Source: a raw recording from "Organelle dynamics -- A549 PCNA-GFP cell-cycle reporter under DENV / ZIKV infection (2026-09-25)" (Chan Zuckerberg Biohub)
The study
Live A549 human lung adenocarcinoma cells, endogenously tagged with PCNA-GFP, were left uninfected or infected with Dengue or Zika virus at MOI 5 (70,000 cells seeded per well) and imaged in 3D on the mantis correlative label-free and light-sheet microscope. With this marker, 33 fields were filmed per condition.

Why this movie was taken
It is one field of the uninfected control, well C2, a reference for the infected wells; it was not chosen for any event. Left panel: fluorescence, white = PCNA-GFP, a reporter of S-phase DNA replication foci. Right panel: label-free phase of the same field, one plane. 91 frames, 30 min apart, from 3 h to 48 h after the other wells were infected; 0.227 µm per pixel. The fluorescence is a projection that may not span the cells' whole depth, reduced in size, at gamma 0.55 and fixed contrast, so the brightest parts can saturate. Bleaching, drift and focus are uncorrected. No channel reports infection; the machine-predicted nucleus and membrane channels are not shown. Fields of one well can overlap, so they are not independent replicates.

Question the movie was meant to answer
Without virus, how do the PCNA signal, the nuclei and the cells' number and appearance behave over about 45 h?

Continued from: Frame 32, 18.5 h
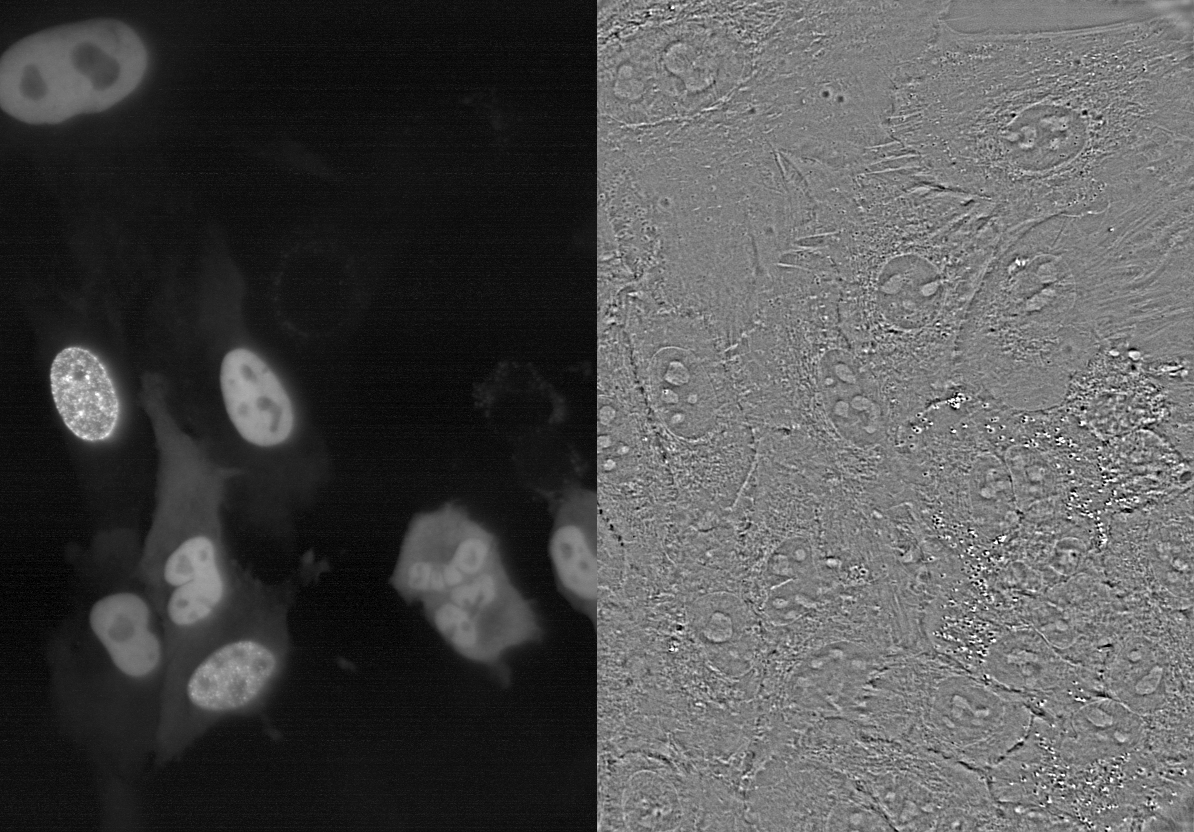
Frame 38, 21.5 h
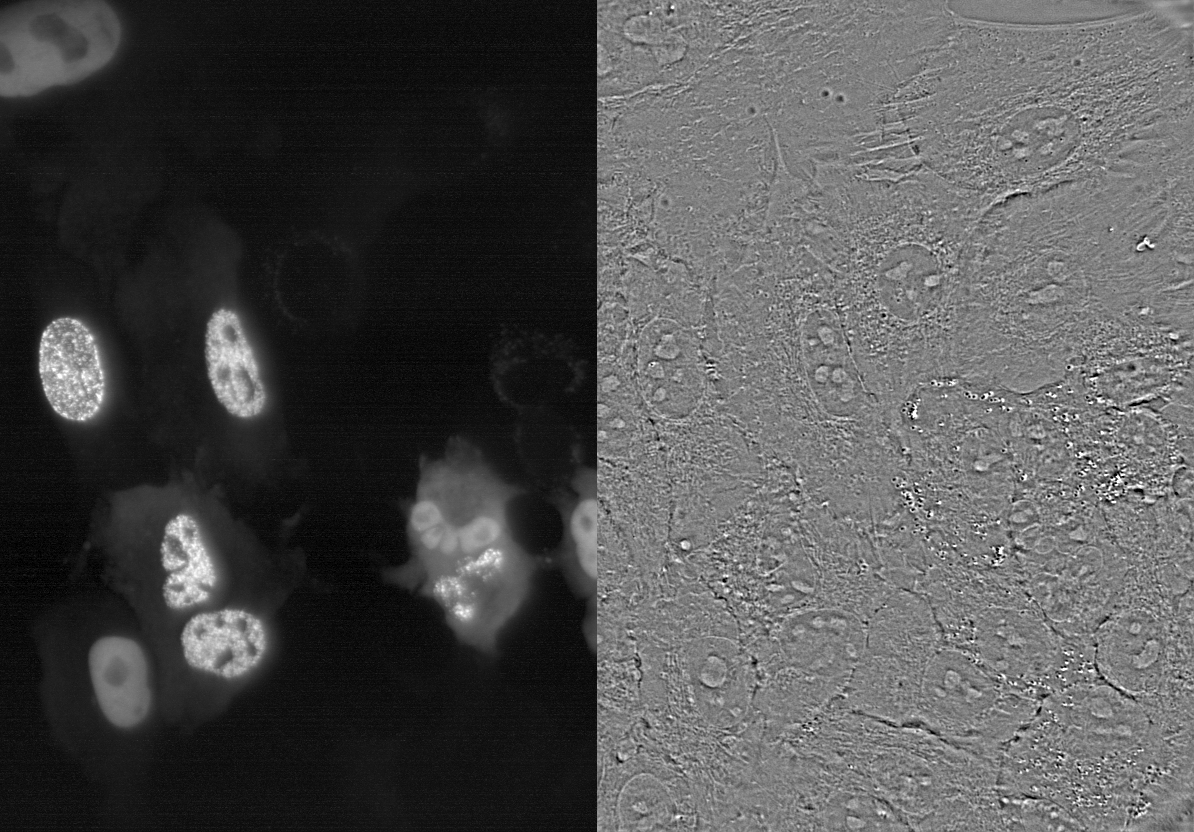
Three more nuclei enter S phase. The two-lobed nucleus loads PCNA across both lobes by 19.5 h, about an hour after its sister, for a G1 of about 6.5 h. This supports one continuous nucleus and shows that its misshapen form did not block S entry. Its cell also retracts the long process and spreads broadly. The smooth upper neighbour, the daughter born at about 5 h, forms foci by 20.0 h after a G1 of about 14.5 h. G1 therefore differs more than twofold within this field. In other work, about a fifth of unperturbed A549 cells lower CDK2 activity after mitosis through p21 [PMC11876327], which could cause such delays, though nothing here reports p21.

In the lobed sister pair, the lower lobes gain bright, clumped foci at 21.5 h while the upper ones stay unspeckled. The lower cell has probably entered S first, which fits two cells better than one shared cytoplasm. PCNA gathering at DNA damage could also explain the clumps.

The long-replicating upper nucleus is still densely speckled, with a clear rim, after 13 h. It has not reached a late-S pattern, so replication is probably slow. The smooth lower-left nucleus shows no S entry.

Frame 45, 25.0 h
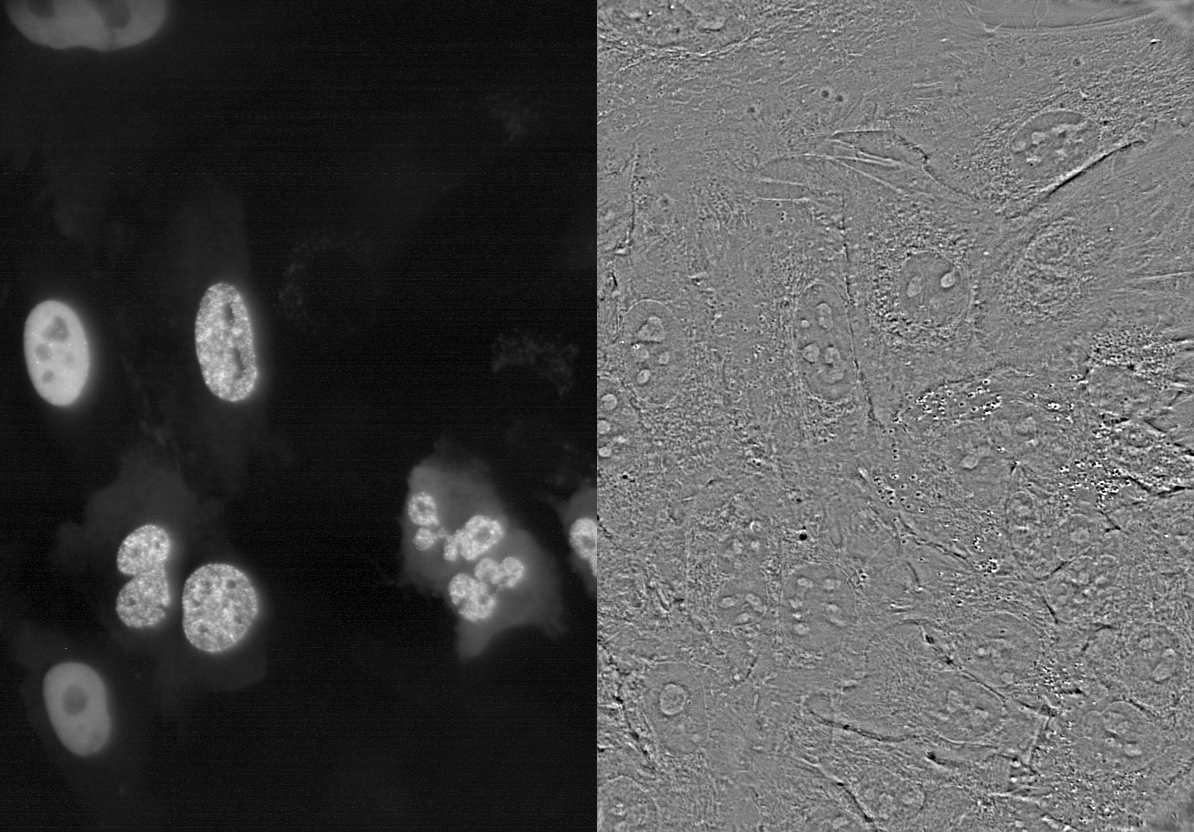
The long-replicating upper nucleus finally completes S phase. Its dense speckles merge into larger, brighter foci from about 23.0 h, leaving separate late-S clusters by 24.5 h and smooth PCNA at 25.0 h. The clamps have been unloaded and the cell is now in G2, after about 16 h of replication. Most of that time was spent in the finely speckled pattern and only about two hours in the coarse one, so the slowness lay mainly in early to mid S, possibly from sparse origin firing or slow forks.

In the lobed sister pair, the upper lobes also gain foci by 22.0 h, only half an hour after the lower ones. That every lobe follows makes local DNA damage a weaker explanation, and sister cells starting S almost together fits well; the gap is a single imaging interval. Their malformed nuclei have not blocked replication.

The two-lobed nucleus, its sister and the upper neighbour continue replicating. The lower-left nucleus stays smooth, probably in prolonged G1.

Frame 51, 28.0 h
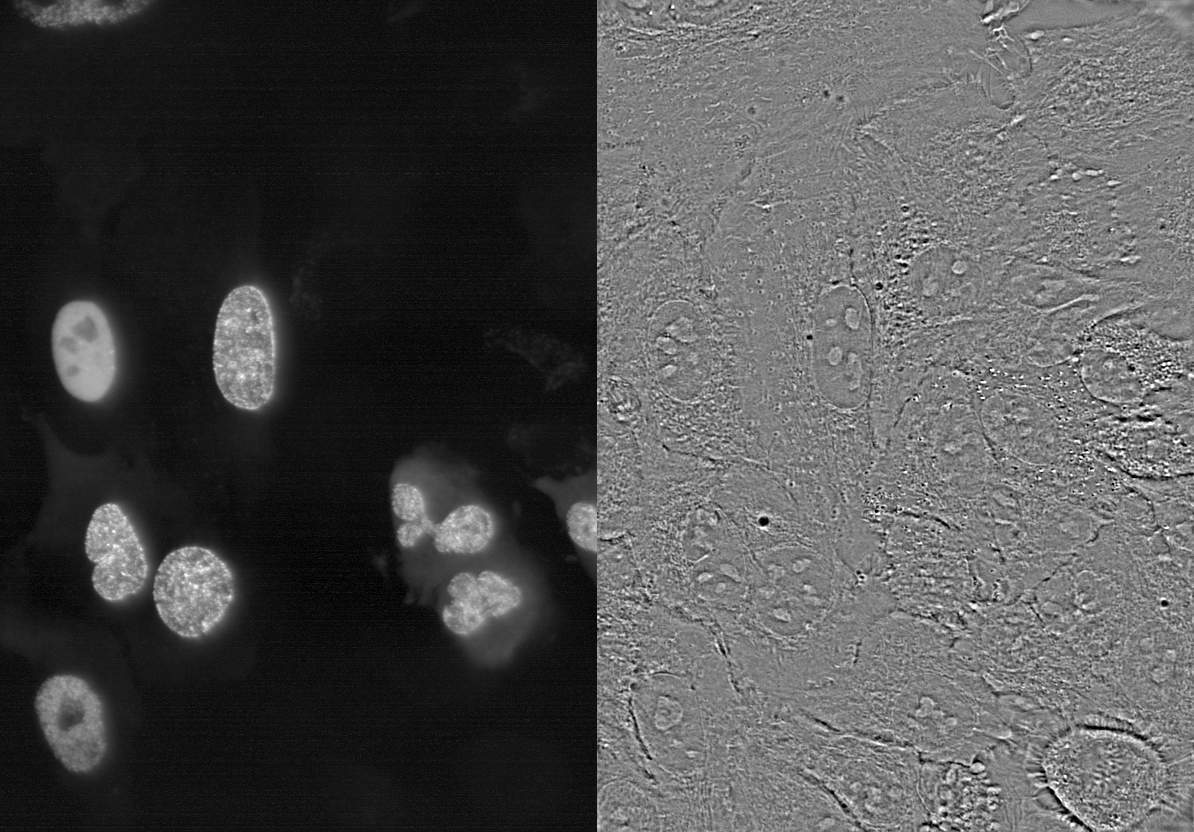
The cell with the long-smooth lower-left nucleus commits to replication, which confirms it was in G1. Its PCNA is even at 25.5 h and gathers into foci by 26.0 h. Born in the 12.0 h division, it spent about 14 h in G1, against 5.5 to 6.5 h in the two-lobed nucleus and its sister. The very large nucleus at the upper edge turns granular by 27.5 h, probably entering S. It has been smooth since it came into view by about 7 h, so its G1 lasted at least 20 h, and its projected area is more than twice that of most smooth nuclei here, so it is probably polyploid.

The elongated nucleus and the two-lobed nucleus's sister shift toward mid S: foci gain contrast, PCNA lines the rim and the nucleolar gaps fill in. The two-lobed nucleus broadens its link into a kidney shape. In the lobed sister pair the lobes swell and crowd together within each cell, probably through import and lamina growth, and by 28.0 h the two groups move apart; fusion of lobes is unproven. The long-replicating nucleus stays smooth, in G2 for at least 3 h.

A PCNA-dark cell beside the droplet-rich group rounds by 25.5 h, separates by 26.0 h and re-flattens by 26.5 h. Others contract onto retraction fibres at 27.0 to 27.5 h, and another rounds at the lower edge at 28.0 h, probably entering mitosis.

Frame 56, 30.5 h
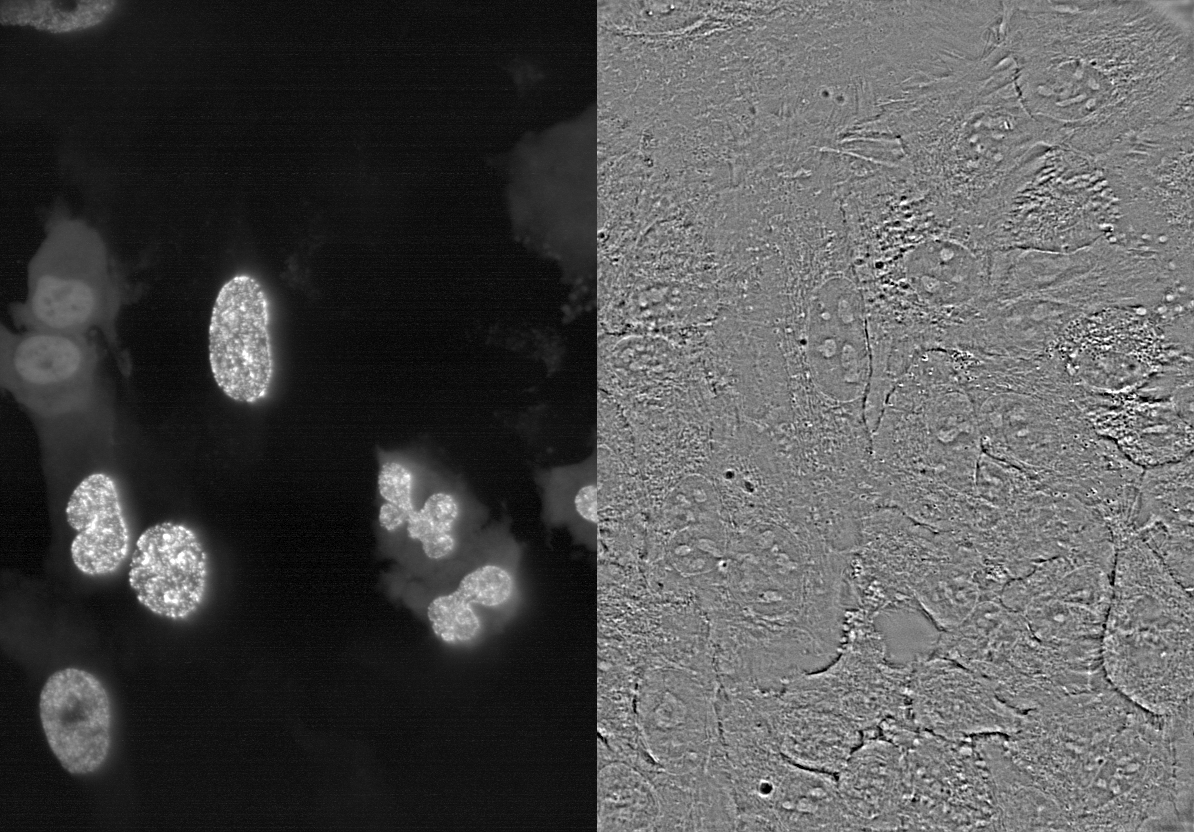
The upper nucleus that took about 16 h to replicate now divides, so its slow S phase did not stop it from reaching mitosis. Its PCNA is nuclear at 28.5 h and fills the cell by 29.0 h, giving a visible G2 of about 3.5 to 4 h. The cell is round at 29.5 h, and by 30.0 h two daughters already have nuclei. Their import is only partial: at 30.5 h nucleoli are visible, but much PCNA is still cytoplasmic.

The elongated nucleus, the two-lobed one and its sister are still replicating after 10.5 to 12 h. Their foci become larger and brighter, most clearly in the sister, suggesting a move toward late S without reaching sparse foci. A dark gap now runs between the two lobed sister cells, so they are separate bodies, and within each, thin PCNA-containing links join the lobes, so each probably holds one connected, misshapen nucleus rather than many.

Near the lower edge, the rounded PCNA-dark cell re-flattens by 28.5 h, probably after dividing. Another contracts by 29.5 h and re-spreads by 30.5 h, also probably dividing.

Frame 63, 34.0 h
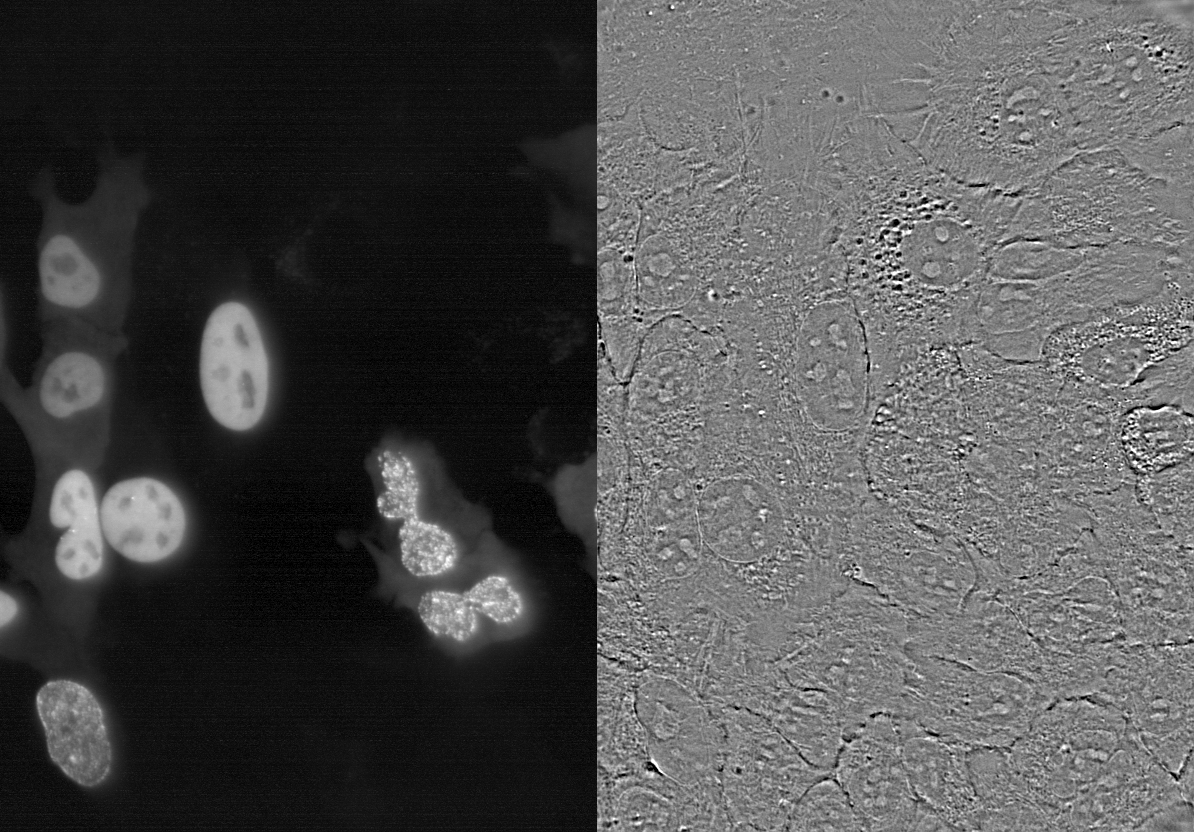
Three nuclei finish replication within about an hour and enter G2. Their PCNA condenses into fewer, larger foci as replication narrows to late-firing chromatin, then spreads evenly as clamps are unloaded. The two-lobed nucleus's sister is in sparse foci at 32.0 h and nearly smooth at 33.0 h; the elongated nucleus follows by 33.5 h, keeping a few faint dots, and the two-lobed one by 34.0 h. S phase lasted about 13.5 to 14.5 h in all three. The sisters started and ended about an hour apart, so the misshapen nucleus replicated at the same pace as its normal-looking sister. Correlated phase lengths in sisters are known from other human cells [PMC6423720].

The lobed sister cells form brighter, sharper foci together, consistent with inherited S timing. The lower-left nucleus is still speckled after 8 h, while the new daughters import more PCNA in G1. The very large upper-edge nucleus moves out of view by 33.0 h, still speckled, so the end of its S phase is not seen.

A PCNA-dark cell at the lower edge divides by 32.0 h; another rounds at 33.5 h and re-flattens by 34.0 h, probably after dividing. Spreading neighbours have closed the bare gap.

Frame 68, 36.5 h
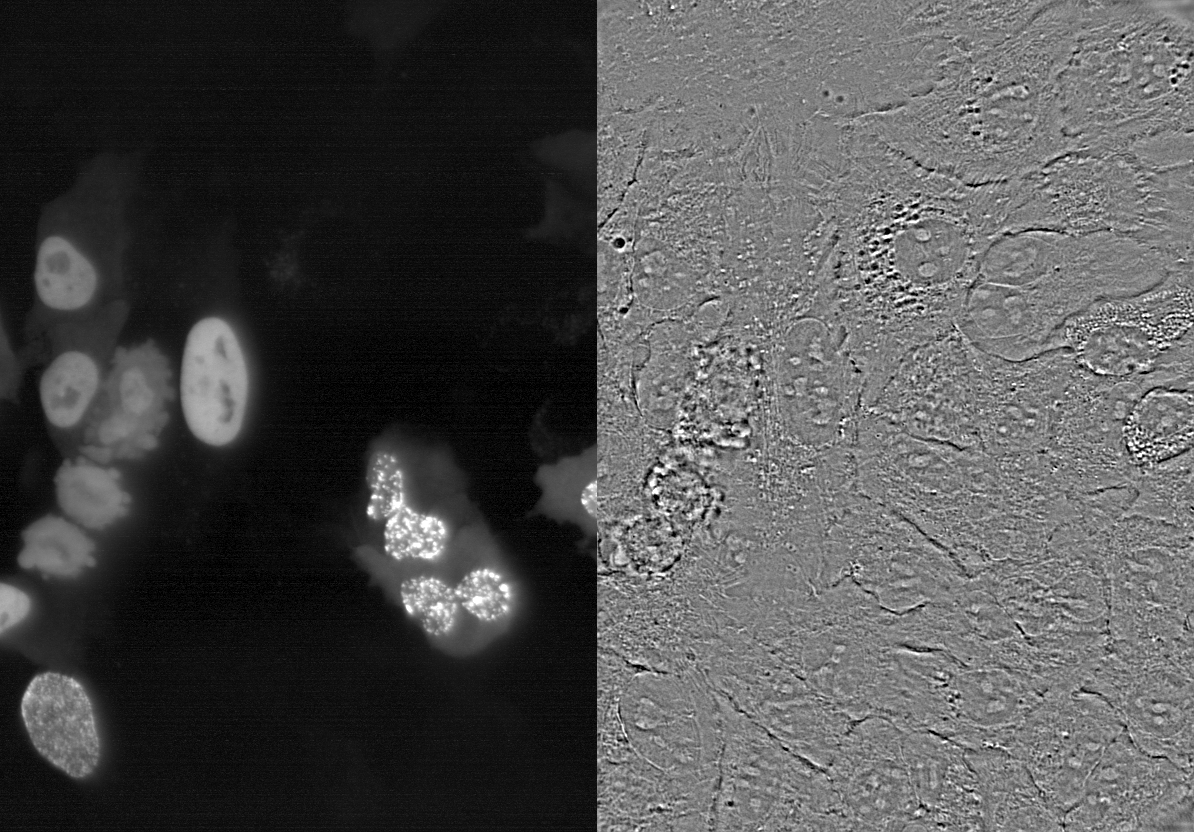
Two G2 sister cells, the two-lobed nucleus and its partner, enter mitosis within about half an hour of each other, some 22.5 to 23 h after they were born at 13.0 h. The sister's nucleoli fade and its PCNA turns streaky at 35.0 h, consistent with prophase condensation. At 35.5 h PCNA fills the round cell except for a faint dark band, probably the metaphase plate, and the cell is elongated and blebbing by 36.0 h. By 36.5 h at least one nucleus is re-forming, but two separate daughters are not yet clear.

The two-lobed nucleus stays intact until 35.5 h, disperses its PCNA by 36.0 h, and forms two blebbing bodies by 36.5 h. Its misshapen nucleus therefore blocked neither replication nor entry into division. Visible G2 was about 2 h in both, whereas the elongated nucleus remains in G2 after 3 h.

Foci become fewer and larger in both lobed sister cells, a shared move toward late S. The lower-left nucleus remains finely speckled after 10.5 h. A PCNA-dark cell rounds briefly at 35.5 h, probably dividing.

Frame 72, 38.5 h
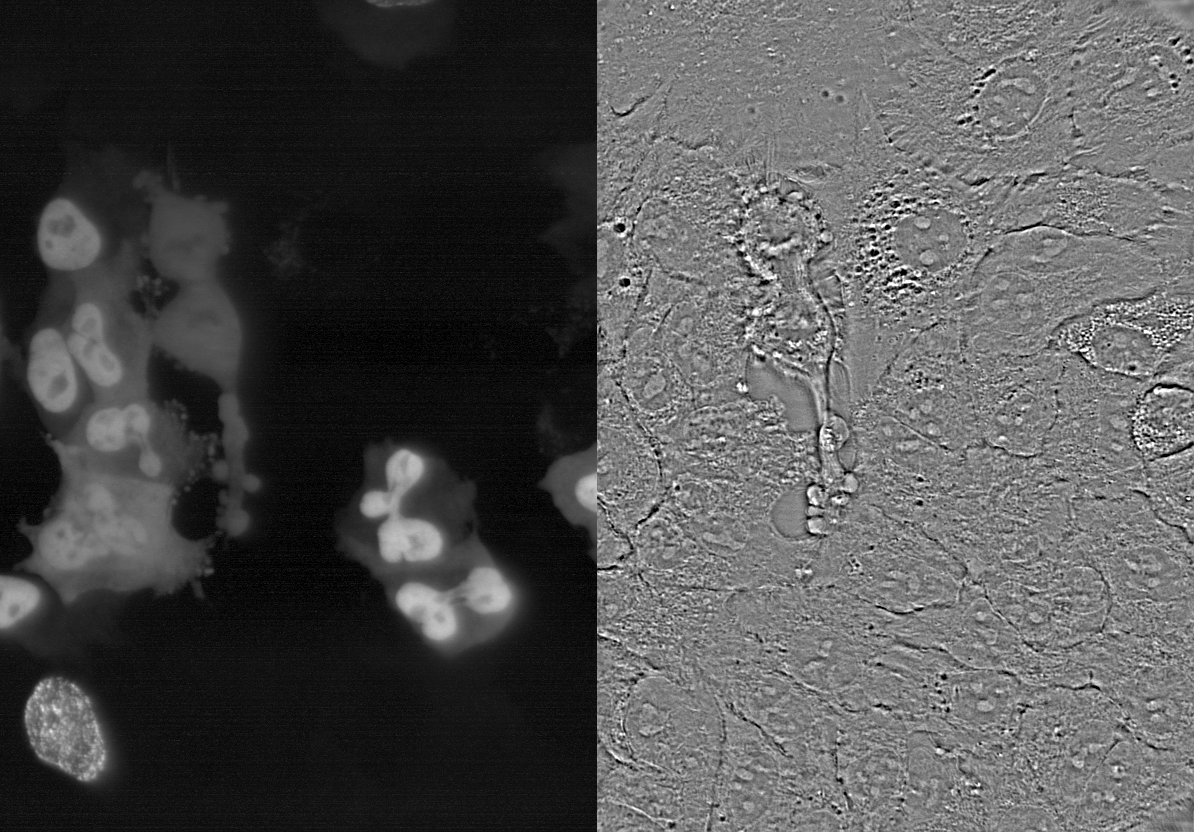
Nuclear reassembly is irregular in both lines descended from the 13.0 h division. The two lower bodies from the two-lobed cell each begin re-forming a nucleus at 37.0 h, then spread into one broad outline by 37.5 h. At 38.5 h this holds at least two faint, lobed nuclei and much cytoplasmic PCNA, so import is slow. Two overlapping daughters and a cleavage that regressed would look alike here. Above, the sister's two daughters re-form a dumbbell nucleus and a three-lobed cluster with a small PCNA body on a stalk. Bridged or missegregated chromosomes could explain these shapes.

The lobed sister cells finish S after about 16 h: the upper one loses its foci by 37.5 h and the lower by 38.0 h. The upper had started half an hour later, so the order has reversed, although each offset is one imaging interval.

The elongated nucleus ends a G2 of about 4 to 4.5 h: PCNA fills its still-spread cell at 38.0 h, about 33 h after it was born, the longest complete cycle seen here. By 38.5 h the cell has contracted into two connected masses with a beaded retraction tail; separated daughters are not yet evident. The lower-left nucleus is still in S, its foci coarsening.

